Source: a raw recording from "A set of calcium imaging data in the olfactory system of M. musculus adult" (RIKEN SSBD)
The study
Two-photon GCaMP imaging in living adult mice of sensory neurons, their axon terminals in glomeruli, and mitral/tufted (M/T) cells, comparing activity during nasal airflow and during odors at several dilutions.

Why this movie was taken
It is one recording of that collection, not chosen for what it shows. A tracheotomized mouse is given fenchone (1:100, from the file name) under artificial sniffing, one cycle per 0.6 s (inferred). GCaMP3 (brighter when calcium rises) is thought to be in M/T cell dendrites in glomeruli. Both panels show the same 509 x 509 µm field, 1.99 µm per pixel. Left: fluorescence in gray. Right: dF/F against the mean of 48-53 s; black no change, red to yellow to white increase, blue to cyan decrease. 88 frames, 0.429 s apart, 3-frame running mean, 39.9 to 77.3 s of an 81 s recording. Stimulus times are not recorded; onset near 55 s is inferred from other trials of the series, offset is unknown. No motion or bleaching correction; single sniffs are not resolved, and flicker or banding may be aliasing.

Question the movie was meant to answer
Does fluorescence change around the inferred odor time, and if so where, when, in which direction and for how long?

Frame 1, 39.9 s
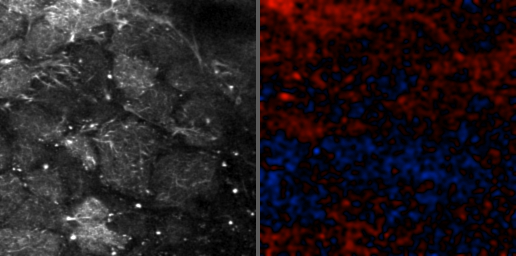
This is the glomerular layer of a living mouse olfactory bulb, probably seen through GCaMP3 in the dendrites of mitral and tufted cells. Each rounded territory, roughly 60 to 125 µm across, is a glomerulus packed with fine dendritic tufts, and darker tissue, where periglomerular cells normally sit, separates neighbours. Brighter strands between some glomeruli are probably M/T dendrites. In the mouse, sensory neurons expressing one receptor type converge on one or a few glomeruli per bulb and release glutamate there; M/T cells depolarize, calcium enters and GCaMP brightens, while periglomerular and short-axon cells can inhibit them. Airflow alone can also drive sensory neurons, through their mechanosensitivity, so artificial sniffing may already impose a rhythm. Fenchone will test which glomeruli add excitation or suppression to that background.

About 15 s before the inferred odor onset, the tufts seem to be in a resting or sniff-driven state, with no glomerulus standing out as a unit. Weak deviations above and below baseline form broad bands that cross glomerular borders, unlike input confined to one receptor channel. They could reflect different tissue rows being scanned at different sniff phases, or slight motion. Resting brightness differs among glomeruli, which may reflect indicator expression or dendrite density as much as calcium.

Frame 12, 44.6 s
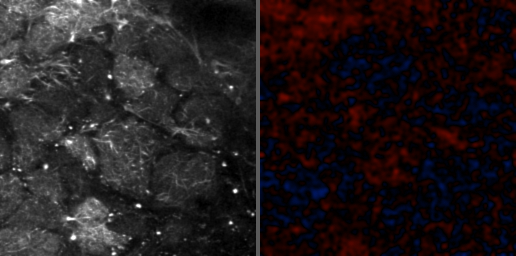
The M/T tufts remain in their pre-odor state, with no sustained response, but their weak fluctuations now partly follow glomerular borders. The large central glomerulus rises slightly near 40.8 s and again near 43.8 s, the bright glomerulus below it is raised near 42.5 s, and the central glomerulus's neighbour on the side away from the brighter tissue dips near 40.8 and 42.9 s, then returns to about baseline. At 44.6 s only faint patches remain. The broad bands of the first note were therefore only part of the background.

Shared fluctuation within one glomerulus would fit tufts that receive the same receptor input; other work shows that sister M/T cells are also coupled by gap junctions and glutamate spillover. Differences between neighbours could reflect spontaneous activity or unequal airflow drive and inhibition. However, 0.6 s sniffs sampled every 0.429 s can alias into a roughly 1.5 s rhythm, so the slow timing need not be real. Any fenchone response must exceed and outlast these fluctuations.

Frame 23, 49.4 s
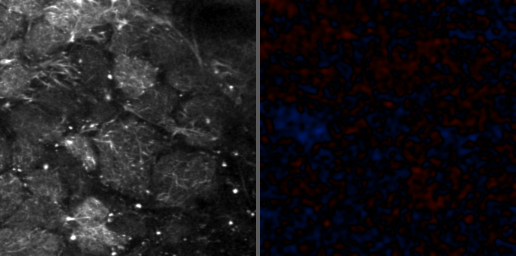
The M/T tufts are still in their pre-odor state: individual glomeruli drift weakly and out of step, with no sustained response. The bright lower glomerulus is raised near 45.5 s, then returns to about baseline, while the central glomerulus's neighbour noted earlier is slightly low from about 45.1 to 46.8 s and then recovers. The small glomerulus just above that neighbour rises around 46.3 to 46.8 s, and the round one between it and the bright glomerulus above the central one rises by about 7% at 48.1 s. At 49.4 s a different territory, across the small bright glomerulus from the central one, is slightly low.

Opposite changes in adjacent glomeruli argue against bleaching or a field-wide shift, and probably reflect unequal airflow drive or local inhibition. The roughly 2 s dip is less easily explained by a 1.5 s alias alone, though slow motion remains possible. Activity has not necessarily quietened since 48 s, because these moments belong to the 48-53 s reference, which pulls dF/F toward zero.

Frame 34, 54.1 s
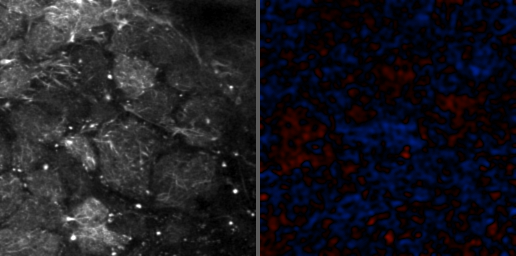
The M/T tufts still show weak, reversible fluctuations rather than an odor response, as expected just before the inferred onset. The territory across the small bright glomerulus from the central one stays low through 50.2 s, is near baseline at 51.1 s, rises at 51.9-52.4 s, fades by 53.2 s and is raised again at 54.1 s. A small dim territory just above the central glomerulus goes from low at 51.1 s to high at 53.2 s. The earlier dip was therefore not lasting suppression.

The bright lower glomerulus is high at 50.2 and 53.2 s and low at 51.1 and 52.4 s, which fits the 1.5 s sniff alias and perhaps airflow-locked input. The slower swing in the first territory fits it less well, so spontaneous excitation or changing local inhibition could contribute. At 54.1 s, a low stripe crosses only the upper part of the central glomerulus and extends past its border, suggesting scan timing or motion rather than inhibition of that glomerulus.

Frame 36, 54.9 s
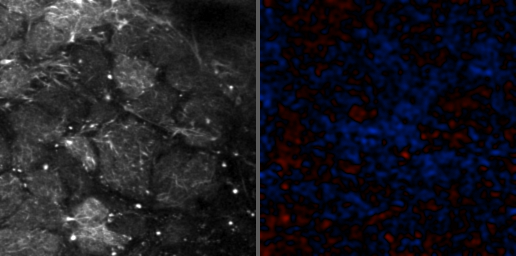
The M/T tufts show no recognizable fenchone response at the inferred onset. Input to strongly activated glomeruli should brighten whole territories, yet the glomeruli raised at 54.1 s are fading: the bright glomerulus above the central one returns to about baseline or slightly below, and the territory across the small bright glomerulus weakens. The glomerulus up and away from the central one stays only faintly raised. Odor may not have reached the epithelium, or transduction and GCaMP3's slow rise may be delaying a visible signal.

The upper central glomerulus stays low, and by 54.9 s weak lowering also reaches the round glomerulus just above and the central one's neighbour. Early inhibition through periglomerular or short-axon cells is possible, but the change is no larger than earlier fluctuations and overlapping averages exaggerate its persistence. That averaging should damp a 1.5 s sniff alias about fivefold, yet most of the bright lower glomerulus's fluctuation so far has had that period, while the central one's neighbour shows almost none. The sniff-locked drive is therefore probably real and confined to some glomeruli.

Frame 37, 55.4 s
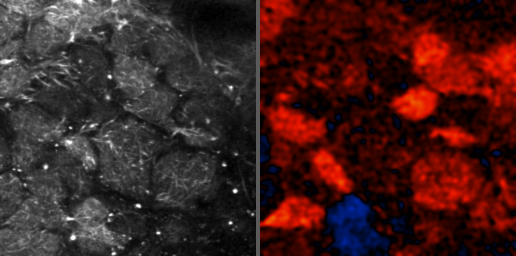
Fenchone has probably reached the sensory neurons, because several glomeruli now brighten as whole units within one frame step. M/T tufts rise most in the round glomerulus just above the central one's neighbour, by about 35%; that neighbour, several territories farther up and away, the one across the small bright glomerulus and a dim elongated glomerulus between the small bright one and the bright lower one also rise. The central glomerulus and the bright one above it stay near baseline. Such border-matched selectivity fits receptor-specific glutamate input driving calcium entry into tufts, and argues against motion. The running mean blurs onset by about a frame, so the order of recruitment is unresolved.

The bright lower glomerulus falls to about 11% below baseline at the same time. Periglomerular or short-axon cells recruited by active neighbours could inhibit its tufts, but fenchone might instead reduce its airflow-driven input; either requires ongoing activity to suppress, and its earlier sniff-period fluctuation suggests it had some. The lowering suggested as early inhibition at 54.9 s was probably background, since the neighbour and the glomerulus above it are now excited.

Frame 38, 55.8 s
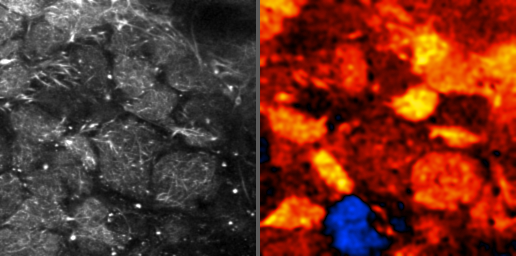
The fenchone response strengthens and widens. M/T tufts in the glomeruli already recruited, including the dim elongated one between the small bright and the bright lower glomeruli, brighten further as whole units, while the central one's neighbour rises less. A dim glomerulus that barely responded at 55.4 s, two territories above the central one toward the brighter tissue, now joins. Continued glutamate release and calcium accumulation would explain the growth, though GCaMP3's slow rise and the running mean can stretch a sudden onset into such a ramp.

The bright glomerulus above the central one and a dim one on the other side of the round responder remain only weakly changed. Such sharp borders fit differing receptor input. The weak rises across the central glomerulus and the small bright one beside it could be weak excitation or out-of-focus fluorescence.

The bright lower glomerulus falls further as its surroundings rise. This strengthens the case for real suppression, whether from local inhibition or reduced airflow-driven input, and argues against a field-wide shift.

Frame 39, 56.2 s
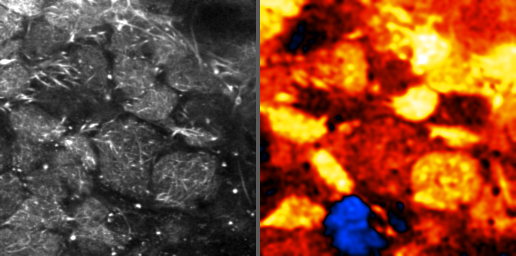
The fenchone response is still building, and M/T tufts brighten further across most recruited glomeruli. The glomerulus beyond the bright one above the central one now leads at about +130%, with the round responder and a territory at the field edge close behind and the elongated glomerulus near +100%. The late-joining dim glomerulus and the central one's neighbour also climb clearly, the latter unevenly, perhaps because its dendrites differ in drive or depth. Repeated sniffs probably sustain glutamate release faster than calcium is cleared, with GCaMP3 kinetics and averaging smoothing the rise.

The central glomerulus gains little and the dim one beside the round responder remains near baseline, so intense activity next door does not simply spread across borders.

The bright lower glomerulus stays suppressed with little further fall, while a dim glomerulus beyond the late joiner, toward the brighter tissue, dips slightly in part. Lateral inhibition could explain both, but the new dip is small, patchy and seen only here, so it may be background.

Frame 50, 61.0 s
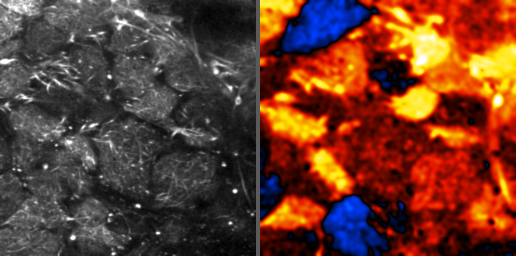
The fenchone response peaks near 57.1 s and then separates into glomeruli that hold their activity and glomeruli that lose it. The strongest M/T response, in the glomerulus beyond the bright one above the central one, reaches the display limit of about +150%, so its true peak is higher. By 61.0 s the round responder, the elongated glomerulus and the territory across the small bright one keep about two thirds of their rise, while the central one's neighbour loses about two thirds of its own. GCaMP3 decays in about a second or less, so lasting brightness implies continued input. The unequal decline argues against bleaching and probably reflects receptor adaptation, presynaptic inhibition of sensory terminals or differing local inhibition; in other work, glutamate input onto M/T tufts itself adapts differently among glomeruli [PMC8059884]. A cell-like profile near the field edge, away from the brighter tissue, becomes intensely bright with the odor, probably one strongly driven neuron.

Suppression also widens. The dip beyond the late joiner, which I called possible background, becomes a sharply bordered decrease by 58.0 s and persists, so it is real. The bright glomerulus above the central one slides more slowly from a weak rise to patches just below baseline. The bright lower glomerulus stays suppressed throughout. These staggered timings suggest inhibition or loss of airflow-driven input that develops differently in each glomerulus, but M/T signals cannot separate them.

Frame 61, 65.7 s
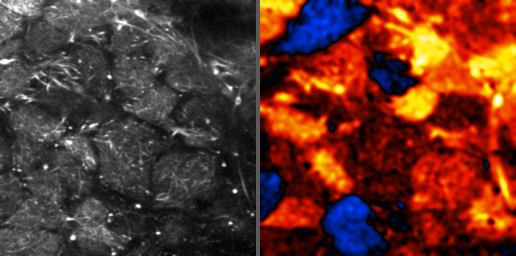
Fenchone-evoked excitation is slowly weakening while suppression persists and, in places, deepens. M/T tufts of the strongest responder and of the round one lose just under a fifth of their 61.0 s rise. The elongated glomerulus and, more clearly, the territory across the small bright glomerulus and the late joiner lose more, and the central glomerulus drifts nearer baseline. With GCaMP3's fast decay, such slow loss fits continuing but adapting input better than abrupt odor removal, although bleaching could add some drift.

The central one's neighbour recovers as a whole from about 61.4 s, peaks near 63.1 s and fades again by 65.7 s. Its earlier decline was therefore not simply steady adaptation; varying drive or inhibition could contribute. A patch and a thin process beside it dim, then brighten, in roughly the opposite phase, perhaps because they receive different input; a small focus shift is less likely, as fixed bright spots elsewhere keep their contrast.

In the bright glomerulus above the central one, patchy lowering becomes more continuous, which suggests gradually building inhibition or loss of airflow-driven input. The two strongly suppressed glomeruli hold steady. Both fluctuated near the sniff-alias period before odor, and that fluctuation has since roughly halved, which supports lost airflow drive; in other work, suppressed M/T calcium nearly always accompanies reduced glutamate input [PMC8059884].

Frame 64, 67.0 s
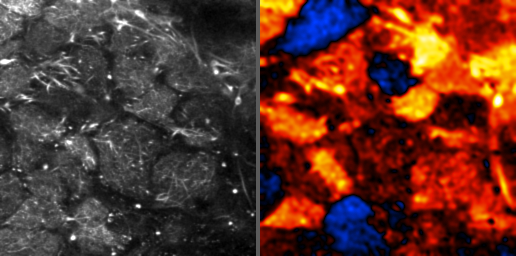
The fenchone response is still maintained, so no abrupt odor removal is visible by 67.0 s. The round responder loses some of its rise, the strongest one holds near +97%, and the elongated glomerulus and the territory across the small bright one stay clearly raised. Continuing glutamate release, slightly weakened in some glomeruli by adaptation or presynaptic inhibition, would explain this.

The dim glomerulus beside the round responder slips from just above baseline to a patchy state around it, with a few spots below by 67.0 s. Building local inhibition is possible, but fading out-of-focus light from its active neighbour would look similar.

The bright lower glomerulus and the one beyond the late joiner remain suppressed. A smaller suppressed territory at the edge of the field weakens its decrease slightly while the adjacent excited one brightens, perhaps through local disinhibition. The central one's neighbour rises a little until 66.5 s and then returns to its 65.7 s level, and the patch beside it dims again.

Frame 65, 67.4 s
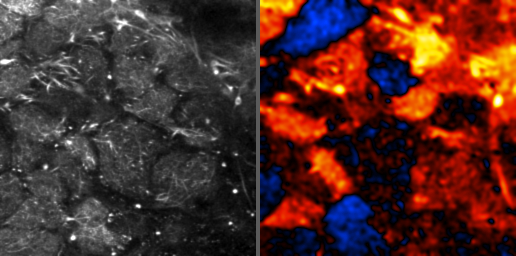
Fenchone-evoked excitation now drops more quickly than the slow decline of the last several seconds. M/T tufts in the round responder lose over a quarter of their rise in one step, and the elongated glomerulus and the territory across the small bright one lose over a fifth. The central glomerulus slips from a faint rise to patches below baseline, and the dim glomerulus beside the round responder shows similar patches. The central one's neighbour dims as a whole. The strongest responder and the excited tissue farther up fall too, by roughly an eighth in most places and more in the territory between them.

Odor clearance, with less glutamate release and falling calcium, could be starting, and the running mean would soften an abrupt end. The two strongly suppressed glomeruli show no relief yet and the late joiner hardly falls, so recovery may differ among glomeruli. The loss also crosses glomerular borders, so sniff or scan timing may contribute. One step cannot separate these.

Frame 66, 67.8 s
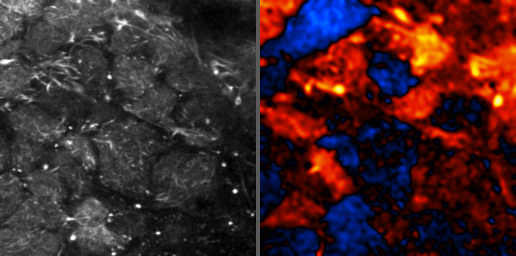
Fenchone-evoked excitation keeps falling, which strengthens the case that odor-driven glutamate release is waning. M/T tufts in the round responder lose another third of their remaining rise, the strongest responder falls from about +84 to +58%, and the elongated glomerulus, the central one's neighbour and the excited tissue farther up also weaken.

The central glomerulus, patchy before, is now mostly just below baseline up to its border with the neighbour, and the strip between it and the small bright glomerulus drops more distinctly. Weakening excitation may be unmasking inhibition or reduced airflow-driven input there.

The bright lower glomerulus begins to recover, from about 15 to 11% below baseline, while the one beyond the late joiner deepens slightly. These opposite steps, together with the loss of excitation, fit odor removal better than a uniform shift in focus or signal, with inhibition or lost airflow drive ending later in one glomerulus than in the other. At the same time a thin process with a cell-like swelling, on the border between the late joiner and the suppressed glomerulus beyond it, starts to brighten while the tissue around it fades.

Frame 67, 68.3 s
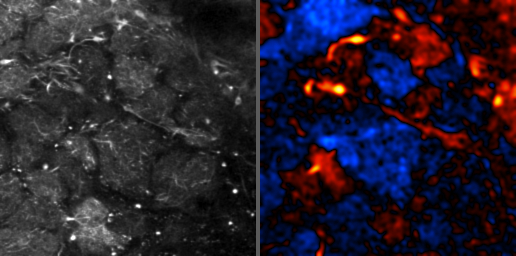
Fenchone-evoked excitation collapses sharply across much of the field, making odor removal more likely than slow adaptation. M/T tufts in the round responder and in the strongest one lose most of their rise, while the territory across the small bright glomerulus, the late joiner and the central one's neighbour approach baseline. Less glutamate release would let dendritic calcium fall. The bright lower glomerulus also recovers much of the way from suppression, as expected if lateral inhibition is lifting or airflow-driven input is returning. This opposite change argues against a uniform downward shift.

Recovery is not general: the bright glomerulus above the central one and the one beyond the late joiner stay suppressed, and the central one falls further, perhaps because inhibition outlasts excitation.

The cell beyond the late joiner, an elongated body with one long thin neurite curving along the glomerular border, brightens further, from about +48 to +74%, as its surroundings dim. Fixed bright spots elsewhere keep their contrast, so a focus shift is unlikely and the cell probably responds to odor offset, as a small fraction of juxtaglomerular neurons do in other work [PMC3578271]. The strand bordering the central glomerulus is different: it stands out only because tissue around it fades faster.

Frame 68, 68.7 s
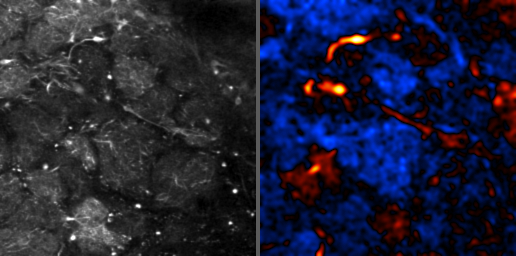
The fenchone pattern keeps dissolving as excitation and suppression both shrink, which makes odor removal more likely. In the strongest responder, beyond the bright glomerulus above the central one, M/T tufts fall from a nearly whole-territory rise to a faint, broken remnant. The round responder loses its rise, falling to around or below baseline. Waning glutamate release followed by calcium clearance would produce this.

The suppressed glomerulus beyond the late joiner now clearly weakens in its decrease, so its persistence at 68.3 s was a delay. Lifting inhibition or returning airflow-driven input could explain this. The territory across the small bright glomerulus falls below baseline, while the elongated responder keeps a small rise and a weakly driven territory beside it keeps the roughly 10% rise it had during odor. The central glomerulus and the bright one above it stay low, perhaps because excitation and inhibition outlast odor unequally.

The cell beyond the late joiner climbs to about twice its reference brightness. In two other fenchone trials of this series the same cell starts dim and brightens at the same time, so this is a repeatable offset response and not a chance shift in focus. Rebound or release from inhibition could drive it.

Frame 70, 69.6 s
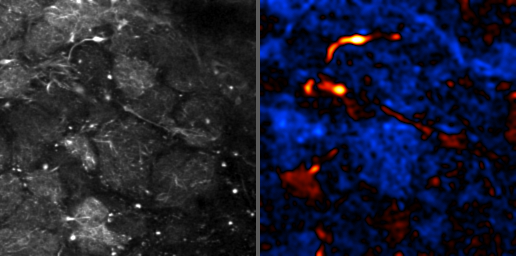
The M/T tufts continue toward baseline from both directions, as expected when fenchone-driven glutamate release ends and inhibition or lost airflow drive recovers. In the bright glomerulus above the central one, suppression weakens clearly by 69.1 s, so its earlier persistence was probably a delay; the central glomerulus stays low. The remnant of the strongest responder is gone and the elongated responder is back at baseline, leaving the weakly driven territory beside it as the clearest whole-territory rise. The territory across the small bright glomerulus goes the other way: strongly excited by fenchone, it is now about 16% below baseline, perhaps through lasting inhibition, depressed release or an afterhyperpolarization.

A raised territory at the field edge, away from the brighter tissue, loses its signal and falls below baseline. The odor-driven cell beside it fades from about +105% at 67.8 s to baseline by 69.6 s, a smooth decay that fits calcium clearance once drive stops. The offset-activated cell beyond the late joiner has meanwhile reached a plateau near +115%, so it is probably still being driven.

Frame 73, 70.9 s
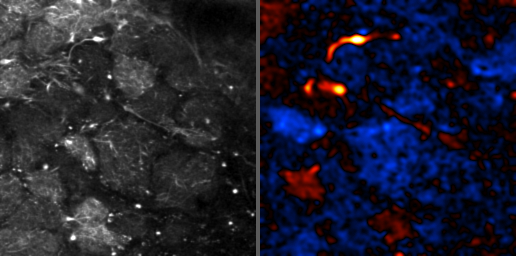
As diffuse lowering fades across much of the field, a few glomeruli still stand out as whole units, so post-odor activity is now easier to separate from background. The weakly driven territory beside the elongated responder stays evenly raised by about 14%, and the dim one beside the bright lower glomerulus becomes more clearly raised. Lingering odor input, spontaneous excitation or lifting inhibition could keep M/T calcium up there.

The central glomerulus stays low, and the territory across the small bright glomerulus keeps a decrease of about 16% that follows its border better than before. The round responder has also settled about 11% below baseline. Since two of these three were strongly excited by fenchone, such bordered lows fit an aftereffect of excitation, such as lasting inhibition or depressed release, better than the diffuse lowering does. Two territories in the brighter tissue at the field edge rise weakly above baseline by 70.4 s and hold at 70.9 s; the rise is within the pre-odor range.

The offset-activated cell beyond the late joiner stays bright and nearly unchanged. Such sustained calcium suggests continued firing and not a single rebound burst.

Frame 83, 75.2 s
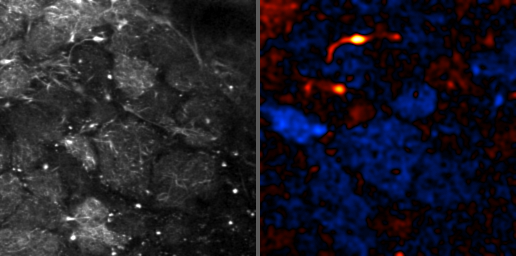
The last clear whole-territory excitation ends, leaving M/T tufts mostly in weak, glomerulus-specific fluctuations like those before fenchone. The weakly driven territory beside the elongated responder is still raised at 71.7 s, fades at 72.1 s and has largely lost its rise by 73.0 s. This decline, over a second or two, fits GCaMP3 decay after drive stops, but the drive could have been lingering odor input or spontaneous excitation. The dim glomerulus beside the bright lower one fades more slowly.

Aftereffects of fenchone have not ended. The territory across the small bright glomerulus stays about 15-17% below baseline and the round responder about 10-13%, both with sharp borders, although both were strongly excited by the odor. Lasting inhibition or depressed release could hold them down. The central glomerulus recovers slowly, from about 13% to 8% below baseline. A small dim territory just above it brightens by 75.2 s, as it did before odor, so spontaneous or airflow-driven activity is likelier than a fenchone rebound.

The offset-activated cell beyond the late joiner stays bright, although its neurite slowly dims, and a hazier cell-like profile nearby, recruited during odor, fades over several seconds. Single cells can thus outlast the glomerular response.

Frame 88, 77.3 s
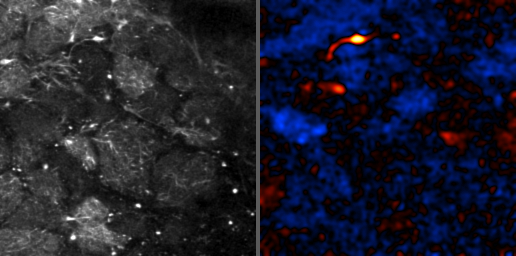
The M/T tufts end the movie without a second fenchone-like response, showing weak, uneven fluctuations. The small dim territory above the central glomerulus holds its rise through 75.6 s, then fades by 76.4 s, fitting a brief bout of spontaneous or airflow-driven input followed by calcium clearance. The central glomerulus stays low until about 76.4 s, then approaches baseline by 77.3 s. Its low was therefore reversible, as lifting inhibition or returning airflow drive would allow, although slow fluctuation is equally possible.

The territory across the small bright glomerulus keeps a strong, bordered decrease of about 14%, and the round responder stays low, less sharply. Both had been strongly excited, so local inhibition or reduced release may persist there about 9 s after the collapse. A small patch in the narrow glomerulus between the round responder and the central one's neighbour brightens from 76.9 s, too locally to indicate renewed whole-glomerulus input.

Lowering across the brighter tissue at 77.3 s crosses glomerular borders, suggesting sniff or scan timing or motion. The offset-activated cell beyond the late joiner remains about twice its reference brightness, so its activity lasts for at least 9 s.

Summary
In the glomerular layer, sensory axons carrying one receptor type release glutamate onto M/T dendritic tufts, whose calcium probably sets this GCaMP3 signal; periglomerular and short-axon cells can oppose it. Before odor (39.9-54.9 s) the tufts fluctuated weakly. Some glomeruli, including those later suppressed, fluctuated mostly at the 1.5 s period expected from aliased sniffs, so they probably carried airflow-driven input. At 55.4 s several glomeruli brightened as whole units while one dimmed. Excitation peaked near 57.1 s, reaching at least +150% in the glomerulus beyond the bright one above the central one, then held in some glomeruli and declined in others; the central one's neighbour fell, recovered near 63 s and faded again. Suppression spread, reaching a second glomerulus by 58.0 s and building more gradually in the bright one above the central glomerulus. From 67.4 s excitation fell, collapsing at 68.3 s, and suppression eased over the next two seconds, as expected if odor input ended. As it did, one cell with a long neurite beyond the late joiner brightened to about twice its reference level and stayed bright. Two strongly excited glomeruli ended below baseline.

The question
Yes: fluorescence changes within one frame step of the inferred onset, in both directions. At 55.4 s multiple glomeruli are excited and the bright lower one is suppressed, far more coherently than before. At 65.7 s strong excitation persists beside several sharply bordered suppressed territories. Mean excitation in five strong responders passes half its peak at about 55.8 s and half its late plateau at about 67.9 s, a response of about 12 s. Two further fenchone trials of the series give half-times within about 0.2 s of these and nearly the same map, so the response is locked to the trial's timing. Fixed bright spots show no step at the collapse, which argues against a focus shift. Valve times are unrecorded, and without an air or other-odor control the movie cannot prove fenchone specificity.

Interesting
1. Suppression had different latencies: immediate in the bright lower glomerulus, by 58.0 s in another, slower in a third. All three fluctuated near the sniff-alias period before odor, and in the first two that fluctuation roughly halved during it. Lost airflow-driven glutamate input is therefore a good candidate, in line with other work in which M/T suppression nearly always accompanied reduced glutamate [PMC8059884]; direct inhibition is not excluded. Imaging glutamate and M/T calcium together, with GABA receptor blockade, would separate them.

2. Two territories strongly excited by fenchone, the round responder and the one across the small bright glomerulus, fall 10-17% below baseline by about 70 s and remain there at 77.3 s. Both lows recur in the two other trials. Excitation may leave inhibition or depressed release behind, with moderate confidence; varied odor durations and longer recordings would test it.

3. The cell beyond the late joiner rose modestly with odor, then more than doubled its signal at offset and stayed bright for at least 9 s, starting dim again and repeating this in the other two trials. Offset cells are known among juxtaglomerular neurons, as a few percent of responders [PMC3578271]. Rebound or release from inhibition could drive it; confidence is high for timing, low for mechanism and cell type. Changing odor duration should shift its onset if it follows offset.

